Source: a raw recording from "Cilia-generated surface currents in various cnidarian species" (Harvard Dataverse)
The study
The authors filmed live cnidarians of many groups (including corals, anemones, octocorals, hydrozoans and jellyfish) after applying a concentrated suspension of fluorescent beads, to trace any water movement along the body surface. There are usually three specimens or colonies per species, with no recorded treatments or controls.

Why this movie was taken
It is one recording of that survey, not chosen for what it shows: live Agaricia lamarcki, colony #2, a plate-forming stony coral with thin tissue over a ridged skeleton. Beads are 63-75 µm; when they were applied is not recorded. It is a single-panel magnified colour video under red fluorescence lighting. Beads are bright dots, clumps or clouds, or discs when out of focus. Tissue and background tints depend on lighting; no tissue stain is recorded and cilia are not labelled. Orientation is unknown; the round black border is the edge of the optics. About 17 µm/pixel (inferred from tracking calibration). The 300 frames, 0.1001 s apart, cover 26.0 to 55.9 s of a 71 s video; one frame in three was kept, and the image was shrunk 4.5x and cropped. Beads can also move by sinking, leftover flow or animal movement, and can stick in mucus; whole-view shifts and focus or brightness changes can come from the camera or operator.

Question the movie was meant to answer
Do beads move along the coral surface, and if so where, in which direction and how fast?

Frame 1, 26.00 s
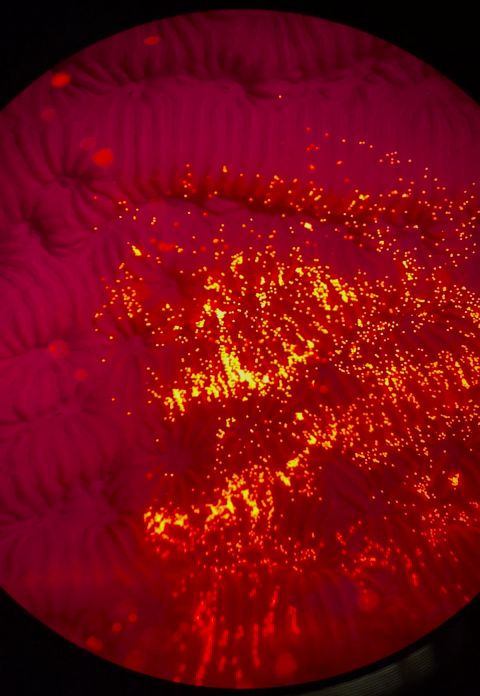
The subject is a sheet of living coral: many small polyps joined by thin tissue stretched over a ridged skeleton. The dark, star-like pits, such as those along the bead-free side, are probably polyp centres. Fine septocostae, the skeletal ribs beneath the tissue, radiate from them and run on over the broad ridges between polyp rows. In other corals, the surface epithelium bears cilia that drive water and mucus, clearing sediment or carrying food toward mouths. Agaricia has very reduced tentacles and is known to rely heavily on mucus and cilia for feeding. Neither cilia nor mucus is labelled here, so the beads must reveal any transport indirectly. At 63-75 µm, each is far larger than an epithelial cell, a load comparable to coarse sediment.

The colony now carries a patchy bead load. Dense clumps form bands that follow the ridge-and-valley relief, and short rows of beads lie parallel to the ribs at the lower edge, while some polyp centres hold few. This could reflect ciliary sorting or mucus binding, but also where the suspension landed and rolled. Larger blurred discs are probably beads out of the focal plane, some perhaps still suspended. A single frame cannot show transport; the test is whether beads move consistently relative to fixed ribs.

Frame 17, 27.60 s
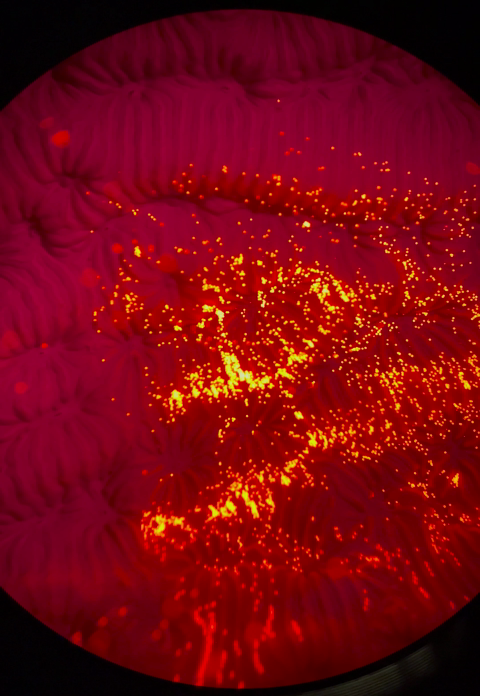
The polyps are already moving beads outward over the tissue, beneath a separate drift in the water above. About three-quarters of the beads that can be followed shift by half a diameter or more in 1.6 s, and among moving beads near polyp centres about three in four move away from the centre. Around the lowest polyps, some climb along the ribs toward the bead-laden ridge at about 0.1 mm/s while others slide the opposite way, toward the rim, at 0.1-0.2 mm/s. Opposed paths under one drift point to a surface drive. Ciliary beating along the ribs is the likeliest, since coral cilia are known to carry particles toward or away from mouths (PMC7200650), but no cilia are seen here. The dense clumps hardly shift.

Several blurred discs, probably high in the water, pass over ribs and pits toward the bead-free flank and slow from about 0.55 to 0.4 mm/s. Sharper beads over the broad upper ridge slide toward the flank and the groove at 0.15-0.3 mm/s.

A lone bead on the far edge of that ridge, beside the next polyp row, moves about one diameter along the ribs toward the groove (about 45 µm/s). One bead cannot show whether it is carried, rolling or eddying.

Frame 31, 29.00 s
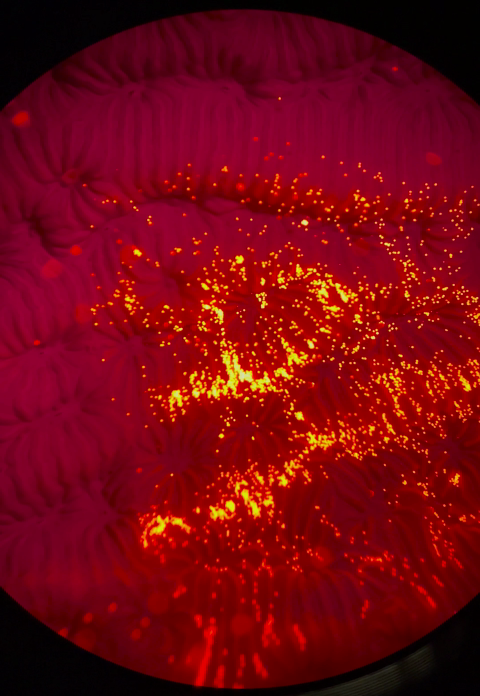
The surface streams keep their pace while the water above falters and surges, so the two layers are driven differently. Over the lower and flank parts of the colony, blurred discs slow to about 0.1-0.4 mm/s near 28 s, then together quicken to 0.4-0.8 mm/s by 29 s, as bulk water would. Below them, beads sliding from the lowest polyps toward the rim stay near 0.1 mm/s, and those climbing to the ridge stay at 0.1-0.12. A leftover current dragging the beads should have made them falter too; a steadily beating ciliated surface need not.

Sharper beads over the broad upper ridge still slide toward the flank and groove at about 0.2-0.4 mm/s, while the largest clumps stay put, probably settled or held in mucus.

Near the groove's flank end, the sparse row of beads leading to a polyp pit creeps at about 0.1 mm/s, and its lead bead comes within roughly 0.35 mm of the pit. Delivery toward a mouth is possible, but this direction also matches the overlying drift.

The lone ridge bead reverses, slipping back by less than a diameter, so it is neither carried steadily nor rolling downslope.

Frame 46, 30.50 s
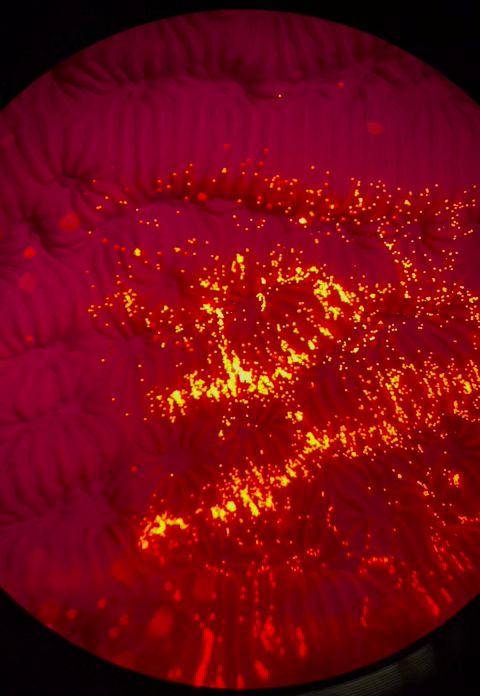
A bead that had been approaching a polyp pit now turns away, which argues against simple delivery to that mouth. The lead bead of the sparse row curves round about 0.35 mm short of the pit and moves back out at about 0.12 mm/s, against the flankward drift overhead. Outward surface flow meeting the drift, or a small eddy between them, could turn it.

Elsewhere the outward streams continue: beads climb from the lowest polyp to the ridge at about 0.13 mm/s, slide to the rim at about 0.1-0.15 mm/s, and cross the ribs below the central polyp at 0.05-0.1 mm/s. The bead count close to the central polyp has fallen by nearly half since the start, so its tissue is being cleared. The dense clumps hold, as expected where streams meet or mucus binds.

The blurred discs peak at about 0.6-0.95 mm/s near 29.2 s and then ease to 0.45-0.75, heading obliquely to the flank and upper ridge. Sharper beads keep 0.3-0.65 mm/s without that pulse and slant toward the groove, so the layers differ in heading as well as speed.

The lone ridge bead keeps moving back until about 30.4 s, then pauses.

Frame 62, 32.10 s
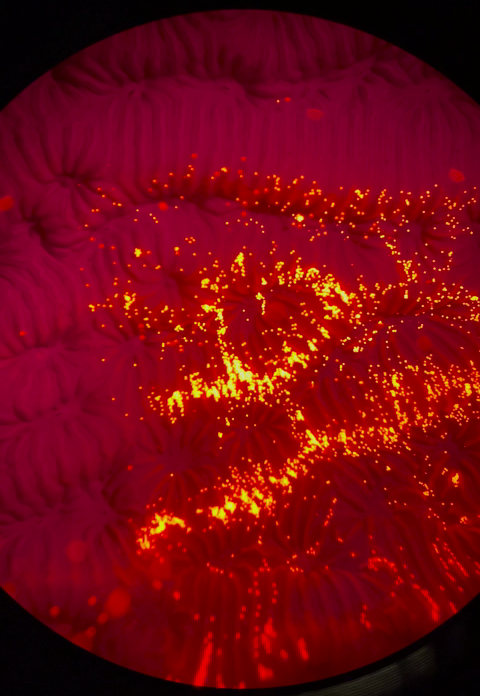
The surface streams run on while the water above slackens again. Blurred discs that crossed ridges and pits at about 0.5-0.75 mm/s near 31 s drop to 0.2-0.45 mm/s by 32.1 s. Beneath them, rimward beads keep about 0.15 mm/s and ridgeward beads about 0.12 mm/s. A second slackening above with no matching fall below supports tissue-driven transport, probably ciliary.

The broad upper ridge has lost most of its scattered beads, which slid toward the groove at about 0.2-0.25 mm/s. Higher, sharp beads still head flankward at about 0.35-0.6 mm/s and slant toward the groove.

The lone ridge bead moves about 1.4 diameters back toward the groove, so it is going to and fro along the ribs rather than travelling. A bead circling in a small near-surface eddy would do this, as could one swinging on a mucus strand. In other corals, ciliary vortices 0.2-0.5 mm across lie close to the tissue (PMC7200650).

Two beads beside the lowest polyp centre do not move while others nearby leave. Flow close to a centre from which streams diverge should be weak, so stillness there need not mean adhesion; nor is there any sign of capture.

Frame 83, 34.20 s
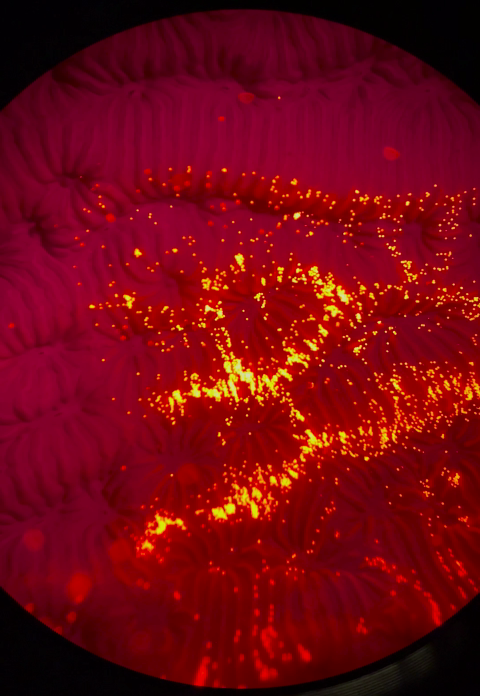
A pulse in the water above again leaves the surface streams unaltered. Blurred discs over the upper ridge and, far across the colony, near the lower flank slow to roughly 0.2-0.4 mm/s, then quicken together after about 32.9 s to 0.55-0.8 mm/s. So broad a pulse suggests bulk water motion, such as swirl or disturbance. Beads sliding rimward hold about 0.11-0.15 mm/s and those climbing to the ridge about 0.1-0.14 mm/s through the same seconds, so drag from the upper water is a poor explanation for them.

The result is visible on the tissue: around the lowest and central polyps fewer than half of the starting beads remain, and those left lie along ribs or in the bands between polyps.

Sharper beads slanting from the upper ridge toward the groove keep about 0.4-0.55 mm/s, unmoved by the pulse, while the blurred discs veer the other way.

The lone ridge bead swings back again, nearly a diameter, the second such reversal, which fits circulation in one spot rather than one-way carriage. The dense clumps and two beads beside the lowest polyp centre hold, perhaps in mucus or where surface flow is weak.

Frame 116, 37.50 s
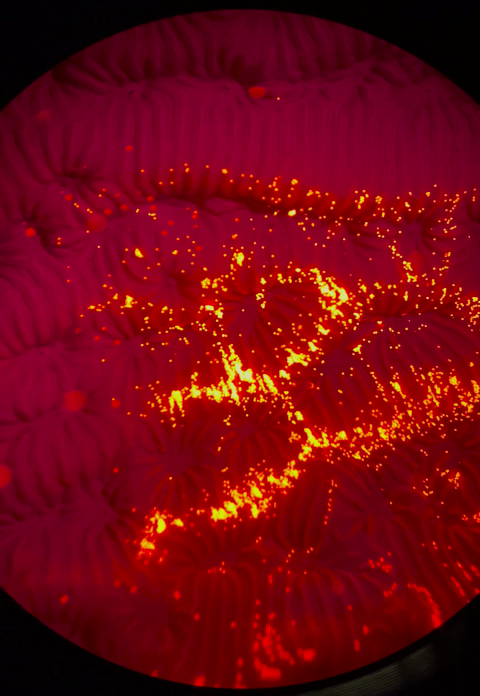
Bead transport has now redrawn the load as an outline of the polyps. The central polyp stands clear inside a ring of beads, and around the lowest polyp fewer than half the starting beads remain. A row of single beads climbs along one rib from there to the ridge at about 0.1 mm/s, while others still slide rimward at a similar speed. Where streams from neighbouring polyps meet, beads do not simply stop: along the lower ridge many creep flankward at 0.05-0.1 mm/s toward a junction between polyps. Ciliary beating outward from each polyp would produce such lines of convergence.

The water above pulses independently. Discs far apart slow to about 0.4-0.65 mm/s near 35 s, then reach 0.9-1.0 mm/s near 36.5 s while swinging more directly flankward. Sharper, probably lower beads near the upper groove ignore the pulse, keeping steady paces between 0.35 and 0.5 mm/s.

The lone ridge bead completes another to-and-fro of about 80 µm along the ribs, so it is not stuck. The largest clumps hold and the upper-groove clump creeps flankward at only about 0.03 mm/s.

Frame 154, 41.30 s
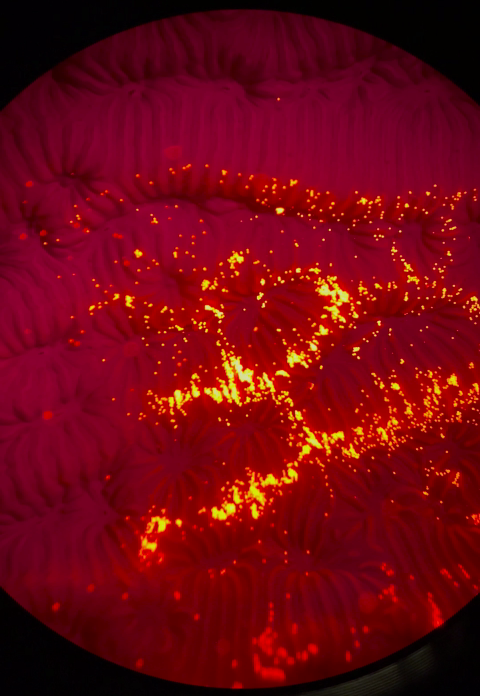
The lowest polyp is now nearly cleared on its ridge side. The row of beads along a rib beside it moves up to the bead-laden ridge at about 0.13 mm/s and most of its members join the load. A bead that had long sat close to the centre also sets off, barely moving at first and then quickening to more than 0.2 mm/s as it climbs. Acceleration away from a centre is what outward ciliary streams should give, since the flow diverges from a still point; release from mucus could also delay the start. Ridgeward motion fits clearance rather than delivery to a mouth.

In the upper groove, a small clump creeps flankward at about 0.06 mm/s.

Overhead, the one disc that can be followed throughout speeds up from about 0.75 to 1.2 mm/s near 38.6 s, then slows to about 0.85. Sharper beads keep steady paces of about 0.4 and 0.5 mm/s, again separating pulsing upper water from a steadier lower layer.

The lone ridge bead still goes to and fro, but its swing shrinks from about 80 to 40-55 µm and each cycle shortens to about 2.5-3 s, as if it were spiralling into an eddy. The largest clumps hold.

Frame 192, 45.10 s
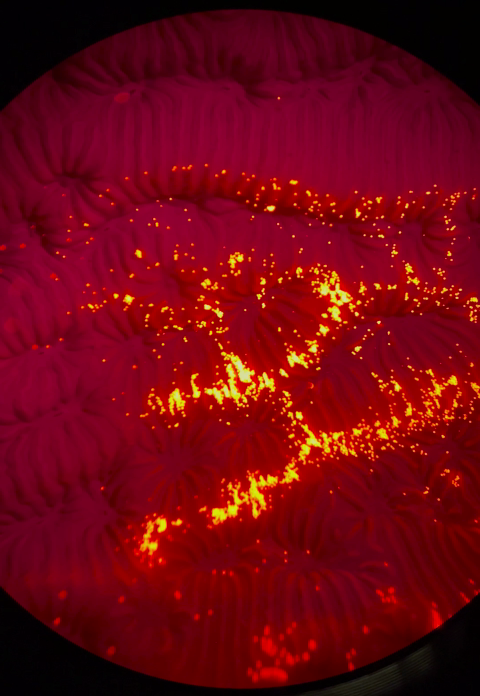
Surface transport from polyp centre to ridge continues until little is left to move. In the lower half, a bead travels about 0.5 mm along the ribs toward the bead-laden ridge, averaging roughly 0.13 mm/s, and the last beads of the row ahead of it join the ridge load. A blurred disc overhead slows from about 0.9 to 0.55 mm/s by 43 s, but over the next two seconds the bead speeds up from about 0.1 to 0.15 mm/s. Unless a bottom current is wholly separate from the water above, local ciliary clearance, perhaps with mucus, fits better.

Below the lowest polyps, a few beads slide along the ribs the opposite way, toward the rim, against the overhead drift. Beads that had lain still beside those centres begin to move out and quicken after about 42 s, reaching about 0.15 mm/s. One overlying current cannot explain both paths.

Two more discs over the upper ridge slow from 0.8-1.0 to about 0.55 mm/s, and one then picks up again, so the upper water still pulses. The upper-groove clump creeps at about 0.04 mm/s.

The lone ridge bead keeps cycling, now by only 30-35 µm every 2.4 s. The largest clumps stay put.

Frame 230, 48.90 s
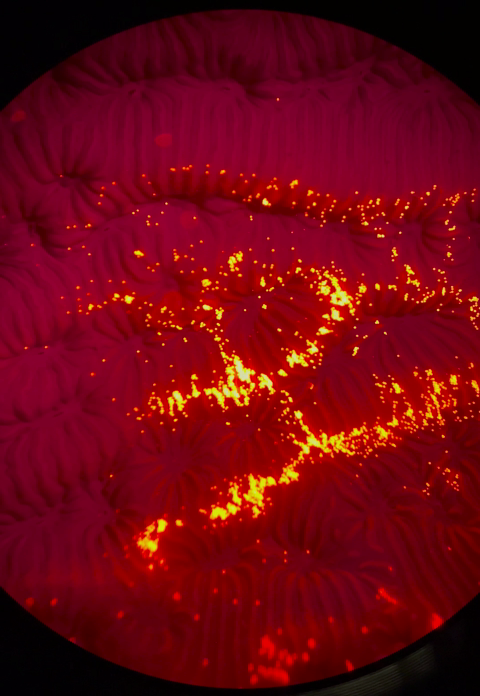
Polyps in the lower half are clearing their last loose beads outward in more than one direction. A bead below the dense load climbs along the ribs to that ridge at about 0.16 mm/s. Below the lowest polyp centre, one bead slides about 0.6 mm the opposite way, toward the lower rim, at 0.15-0.17 mm/s, and another does likewise at about 0.14 mm/s. Two more that had sat beside a neighbouring centre since early on now set off rimward and quicken steadily to about 0.2 mm/s. Still near the centre, faster down the ribs: this pattern fits cilia beating away from the mouth, although release from mucus could set the start.

Overhead, well-separated discs keep one oblique heading at about 0.9-1.05 mm/s, so a single overlying current does not readily explain opposed paths. Rolling downslope could help the rimward beads but not those climbing to the ridge.

Near the rim, a loose group of beads draws together into a tight streak, perhaps gathered where streams meet or bound by mucus. Four beads beside the lowest polyp centre hold, as do the largest clumps. The lone ridge bead still cycles by about 25 µm every 2 s. The upper-groove clump creeps at about 0.04 mm/s.

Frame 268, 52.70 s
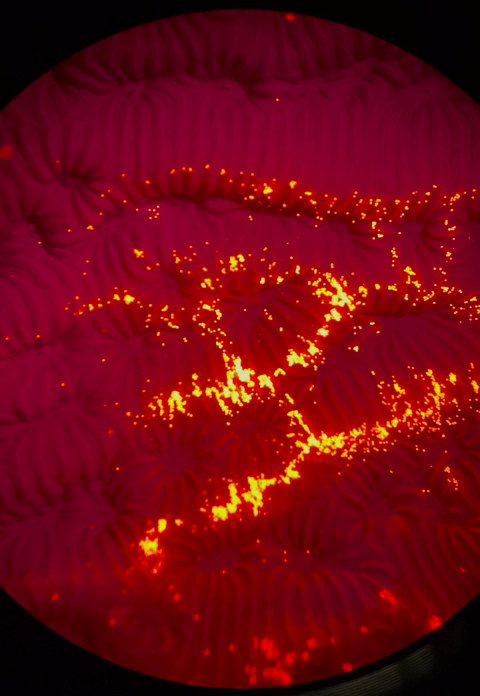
Polyp tissue near the lower rim is carrying beads outward in an organised surface stream. Three beads on neighbouring ribs below the lowest polyp centres slide almost abreast toward the rim, covering 0.7-1.1 mm at about 0.2-0.3 mm/s, somewhat faster than the earlier rimward beads.

The water overhead goes the opposite way and pulses again. Blurred discs slow to about 0.55-0.8 mm/s near 50.3 s, surge to 1.1-1.2 near 51.3 s, then ease. All three rimward beads keep their pace through this doubling. Opposed, steady motion makes direct drag from the upper stream unlikely and fits cilia beating away from the mouth, which in other corals is thought to clean the surface (PMC7200650). Rolling downslope or a return eddy near the surface remains possible for this one direction.

In the upper groove, the small clump stops creeping flankward and climbs along the ribs toward the broad upper ridge at about 0.05 mm/s, which the flankward drift alone would not do.

Clearance is still patchy: the beads beside the lowest polyp centre and the largest clumps hold, through adhesion or because surface flow is weak there. The lone ridge bead keeps circling on the spot, a third of a diameter every 2 s.

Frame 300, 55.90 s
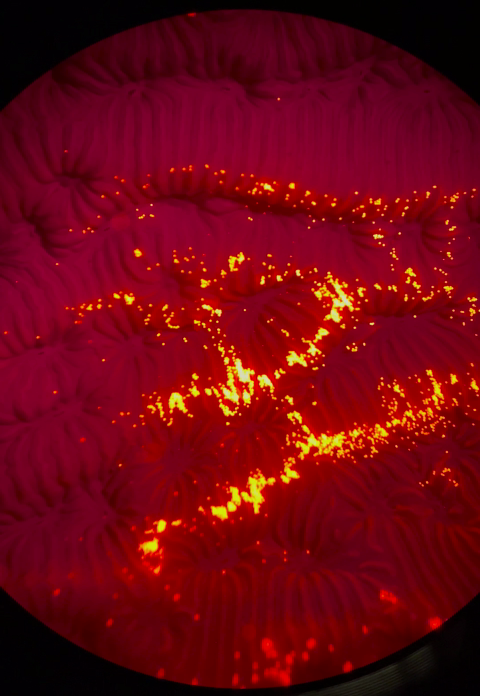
The coral still moves its few remaining loose beads away from polyp centres, now also at the flank end of the upper groove. Beside one pit there, a bead at first hardly moves, then climbs toward the broad upper ridge, covering about 0.2 mm, mostly after 54 s and slightly against the flankward drift. Around the next pit, beads slide outward the other way at about 0.1-0.2 mm/s, also against that drift, so overhead drag is a poor explanation. Ciliary beating, perhaps with mucus, fits, though local eddies could contribute.

The organised rimward stream persists where it still has beads: two of the three go on to the rim at about 0.15-0.25 mm/s, and the third stops at the bead cluster there. The beads by the lowest polyp centre and the dense ridge clumps hold, and the upper-groove clump creeps ridgeward at only about 0.02 mm/s.

The upper water has not calmed everywhere. A disc over the lower half nearly stalls, at 0.3 mm/s near 53.7 s, then surges to about 1 mm/s, while one at the far edge of the upper ridge holds about 0.5 mm/s.

The lone ridge bead still cycles every 2 s. No capture at a mouth is visible; the ridges and rim retain most of the load.

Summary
Polyps in this coral share a cleared-surface pattern that runs from the first seconds: each moves beads outward along its ribs, and neighbouring streams meet in narrow bands between polyp centres or run off to the rim. Around the lowest polyp, beads within 0.6 mm of the centre fall from 27 to 10 by 37.5 s and 4 by 41.3 s; around the central polyp they fall from 58 to 15 by 37.5 s and 9 at the end. Single beads climbed to the ridge at about 0.1-0.2 mm/s and slid rimward at 0.1-0.3 mm/s. Band cores held, and many beads crept along the lower ridge toward a junction. Above, water slid flankward at roughly 0.1-1.2 mm/s in repeated pulses (for example near 29, 33.6, 36.5, 38.6, 51.3 and 54.5 s); this looks like bulk motion, and the surface streams did not follow it. The lone bead on the upper ridge was not stuck: it went to and fro, with swings shrinking from about 80 to 25 µm and cycles shortening from nearly 5 to 2 s. Ciliary beating, perhaps with mucus, probably drives the surface layer, but neither was seen. No capture at a mouth was visible.

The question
Yes. Beads move along the surface, mainly away from polyp centres along the ribs, toward the bands between polyps or the lower rim, at about 0.1-0.3 mm/s. The upper-groove clump crept flankward at 0.02-0.06 mm/s until about 49 s, then turned ridgeward. Oppositely directed paths beneath one overhead drift, and steady surface speeds while that drift stalled near 28 s and doubled near 51 s, argue against a leftover current. Rolling could help the rimward beads, but beads also climbed out of polyp pits to ridges, if the relief is read correctly. A second colony filmed the same way also shows beads sliding along ribs into bands. The cause remains inferred, because there is no cilia-arrested control. The faster flankward beads report the water above, not surface transport.

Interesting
1. Bead bands form a network between polyps (clear by 37.5 s). They probably mark lines where neighbouring polyps' outward streams collide, making ridges temporary waste-collection sites. The pattern is clear; the mechanism is moderately likely. Test: map near-surface flow with small tracers, image ciliary beating on both sides of a ridge, and repeat with cilia arrested and with the colony tilted.

2. Some beads sat beside polyp centres for 10-20 s, then left and sped up as they travelled outward; others never left. Weak flow at the point from which streams diverge could explain this, as could mucus adhesion and release. The lone ridge bead's shrinking, quickening cycle suggests a bead spiralling into a small eddy; ciliary vortices 0.2-0.5 mm across are known in another coral (PMC7200650). Both readings are uncertain. Test: label mucus with a lectin, and view the surface from the side with small tracers.

3. Inert beads leave polyp centres without visible capture, and one that approached a pit turned away about 0.35 mm short of it (29-30 s). The tissue may be in a cleaning mode that food could change; cilia in corals can carry particles toward or away from mouths (PMC7200650). This is speculative, and 30 s is short. Test: offer food-coated and plain beads to the same polyps.

